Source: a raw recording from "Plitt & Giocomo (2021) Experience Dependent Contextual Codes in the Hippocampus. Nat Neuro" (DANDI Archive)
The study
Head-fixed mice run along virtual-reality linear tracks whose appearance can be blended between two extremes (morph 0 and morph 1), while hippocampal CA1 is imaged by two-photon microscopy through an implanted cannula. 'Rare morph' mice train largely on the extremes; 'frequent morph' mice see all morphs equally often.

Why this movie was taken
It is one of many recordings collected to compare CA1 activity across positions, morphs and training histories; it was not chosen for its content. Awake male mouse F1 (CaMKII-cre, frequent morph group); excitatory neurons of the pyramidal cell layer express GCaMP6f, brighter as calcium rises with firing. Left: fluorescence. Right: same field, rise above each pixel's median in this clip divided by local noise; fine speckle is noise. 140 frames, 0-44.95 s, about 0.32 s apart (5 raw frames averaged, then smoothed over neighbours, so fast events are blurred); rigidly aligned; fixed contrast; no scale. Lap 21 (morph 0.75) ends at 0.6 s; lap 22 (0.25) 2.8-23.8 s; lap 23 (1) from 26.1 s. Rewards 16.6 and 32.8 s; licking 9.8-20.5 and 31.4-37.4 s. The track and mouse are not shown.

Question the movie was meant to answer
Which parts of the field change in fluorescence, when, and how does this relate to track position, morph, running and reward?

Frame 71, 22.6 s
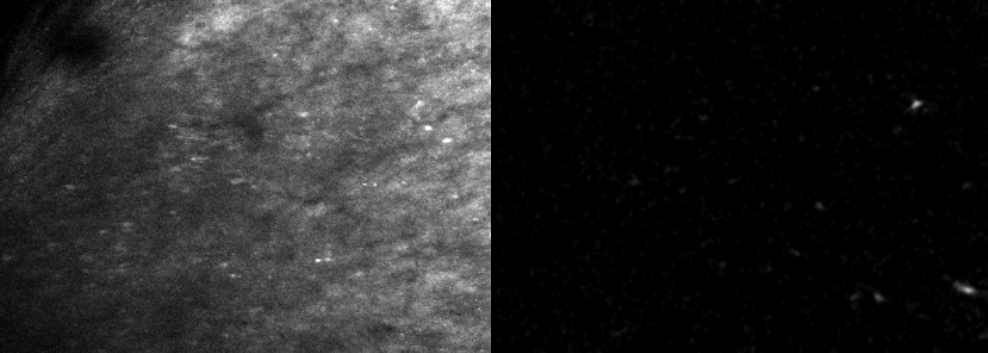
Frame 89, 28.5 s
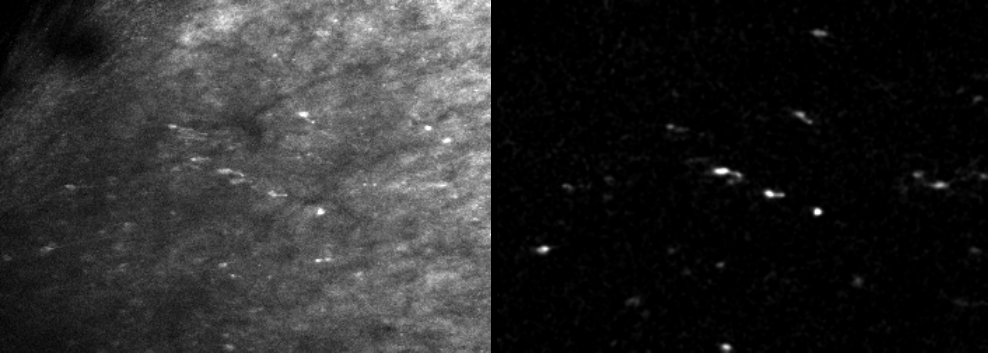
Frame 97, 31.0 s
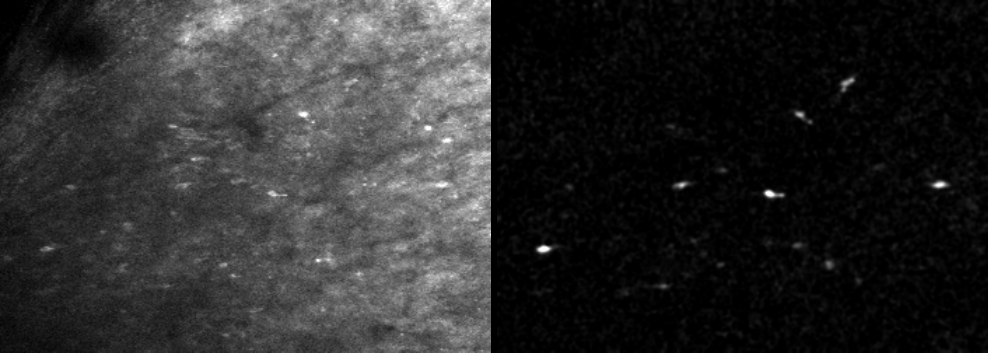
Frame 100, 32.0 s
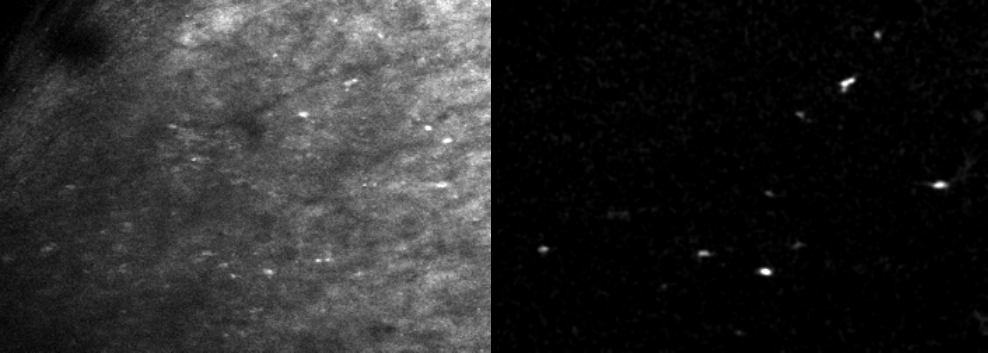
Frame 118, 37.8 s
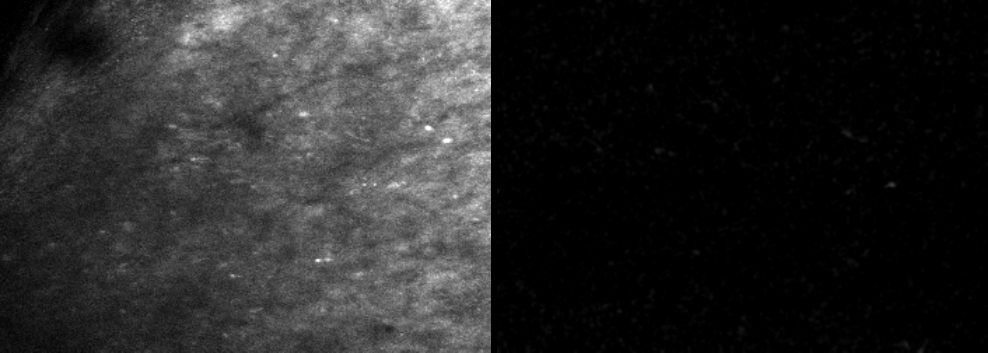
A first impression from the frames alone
A thin process is active only during the two post-reward stops and is among the last sources lit as CA1 goes quiet. Seen: this process is faint already at 17.8 s, clear at 19.1 s, and still faint at 20.4-21.7 s. It returns at 34.6 s, peaks at 35.6-35.9 s and remains barely visible at 37.2-37.8 s, when almost everything else is dark. I find no clear rise in the sampled running frames. Known: most CA1 place cells fire less in immobility. Inference: it may belong to a cell tuned to immobility, drinking or time since reward. The rewarded positions differ by over 100 cm, so a single place field explains it poorly. The soma is not identified.

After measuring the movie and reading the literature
One thin process glows mostly after two rewards
In one mouse's hippocampus, one thin, curved neuronal process brightened clearly only around two stops for a drink, but one of its pulses came as the mouse was setting off again, and among about 150 active sources one such pattern is expected fairly often by chance.

First what failed. The process is not active only in the stops. With windows ending when licking ended and the mouse was moving again, none of 148 merged sources, this one included, was active in both stops and little elsewhere. The tests that would show tuning to reward, drinking or immobility (all laps, unrewarded stops, omitted rewards) cannot be run on a 45 s clip with two rewards.

What is seen is solid. A short curved structure brightens along its whole length, with its two ends together. In the plain fluorescence it rises by 22 grey levels after the first reward and 50 after the second, against a 99.9 % noise level of 7. The picture is steady and the surround flat. Averaging and smoothing can blur its timing but not create it.

After the reward at 16.6 s it peaks at 18.4 s, decays, then peaks again at 21.0 s, after licking ended, in a bin with mean speed 21 cm/s. After the reward at 32.8 s it begins near 34.3 s and peaks at 35.9 s. A faint blip at 41.7-43.3 s, during running, lies at the noise limit. Late in the second stop it is the brightest detected source from 35.6 to 37.5 s, while lit sources fall from about ten to one. In the first stop many others stay lit.

Is it more than chance? With generous windows, two of 148 sources fit (this one and another); shifting traces in time gives at least two in 10 % of runs and at least one in 42 %. Asking for most of the signal in the stops gives one source, matched in 39 % of runs. Taken alone, the trace does better (4.3 % of shifts; speed correlation -0.56), but it was chosen after being seen. Sparse firing by one cell is therefore enough, and a reward- or stop-related cell remains a fair second. A single place field does not explain the largest event, at 259 cm, though track-end firing could explain the rest.

The process could not be found in the same mouse's other clip, which shows a different field. No source of this kind was found in F3 (three rewards) or in R4's unrewarded slow periods, but chance predicts almost none there, so these zeros say nothing.

Reward-following CA1 cells are known (PMC12229899), as are cells that fall at run onset (PMC12712063) and CA1 activity at rest (PMC13400744). The source paper could not be opened. Nothing here is established as new. Aligning this trace to all laps of the raw recording would settle it.

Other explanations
1. Reward-, drinking- or stop-related cell, about 30 %. For: 2 of 2 rewards, at 380 and 258 cm, in morphs 0.25 and 1. Against: variable delay, one of three pulses after licking ended and with the mouse moving again, strict-window test failed. Reward, licking and stopping coincide here; the deciding tests (all laps, unrewarded stops, omitted rewards) cannot be run on this clip.
2. Spatial firing near the track's end (about 375-430 cm) plus one other event, about 10 %. For: pulses at 17.8-22 s (377-410 cm), weak blip at 379-404 cm, small rise near 429 cm at the start. Against: the largest event is at 259 cm, and the blips are at noise level.
3. Ripple-related reactivation, about 5 %. Against: events last seconds, no clear co-active set in the correlation map; no field potential, so untested.
4. Display, averaging or motion artefact, under 2 %. The clip's 5-frame averaging, 1-2-1 smoothing and local-noise division blur events over about 1 s and shift onsets slightly, but cannot create a shape that returns in the same pixels; it is in the unsubtracted left panel, the surround is flat, head and tail agree, and alignment is stable. The 45 s excerpt matters more: with only two stops it can make a sparse cell look stop-tuned. One imaging plane means the soma, or an overlapping cell above or below, is not excluded.

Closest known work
Nearest that I opened: PMC12229899 (passages). Same: two-photon CA1 in mice on VR tracks, firing that follows reward when its position changes; it suggests that earlier reward-specific cells are a subset. Differs: many cells and trials, and spatial analyses exclude speed below 2 cm/s. 
PMC12712063 (opened, passages): 19.4 % of CA1 pyramidal cells ('PyrDown') drop at run onset and ramp up towards reward. Same: more activity before than after run onset. Differs: electrophysiology; here a pulse occurs around restart.
PMC13400744 (opened, passages): CA1 place cells keep coding location in imposed immobility. Same: activity at rest. Differs: electrophysiology, brake stops.
Not open: PMC7023678 (Gauthier & Tank, reward-coding population; known here through the reference) and PMC5037107 (Kay et al., CA2 immobility; cited).
Background, opened: PMC9636178, PMC6428725, PMC10016193 (not relevant).
Left as new: nothing established; a single unlabelled process is an anecdote within known classes.

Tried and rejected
Soma by correlation: the process itself gives 0.98 (head) and 0.91 (tail). The next peak, 0.71 at y298 x185, never rises well above noise (one frame at 3.1 SD, 34.6 s), so it is no partner. Matching the field to rec_15970236 by small rotations, 180 degrees and mirroring failed. An early script crashed on array sizes and was redone in a check. Merged-source and strict-window tests were added after review; the strict-window one went against the 'only in stops' claim. My earlier use of the zeros in F3 and R4 as weak negative evidence is withdrawn, because chance predicts almost none there.

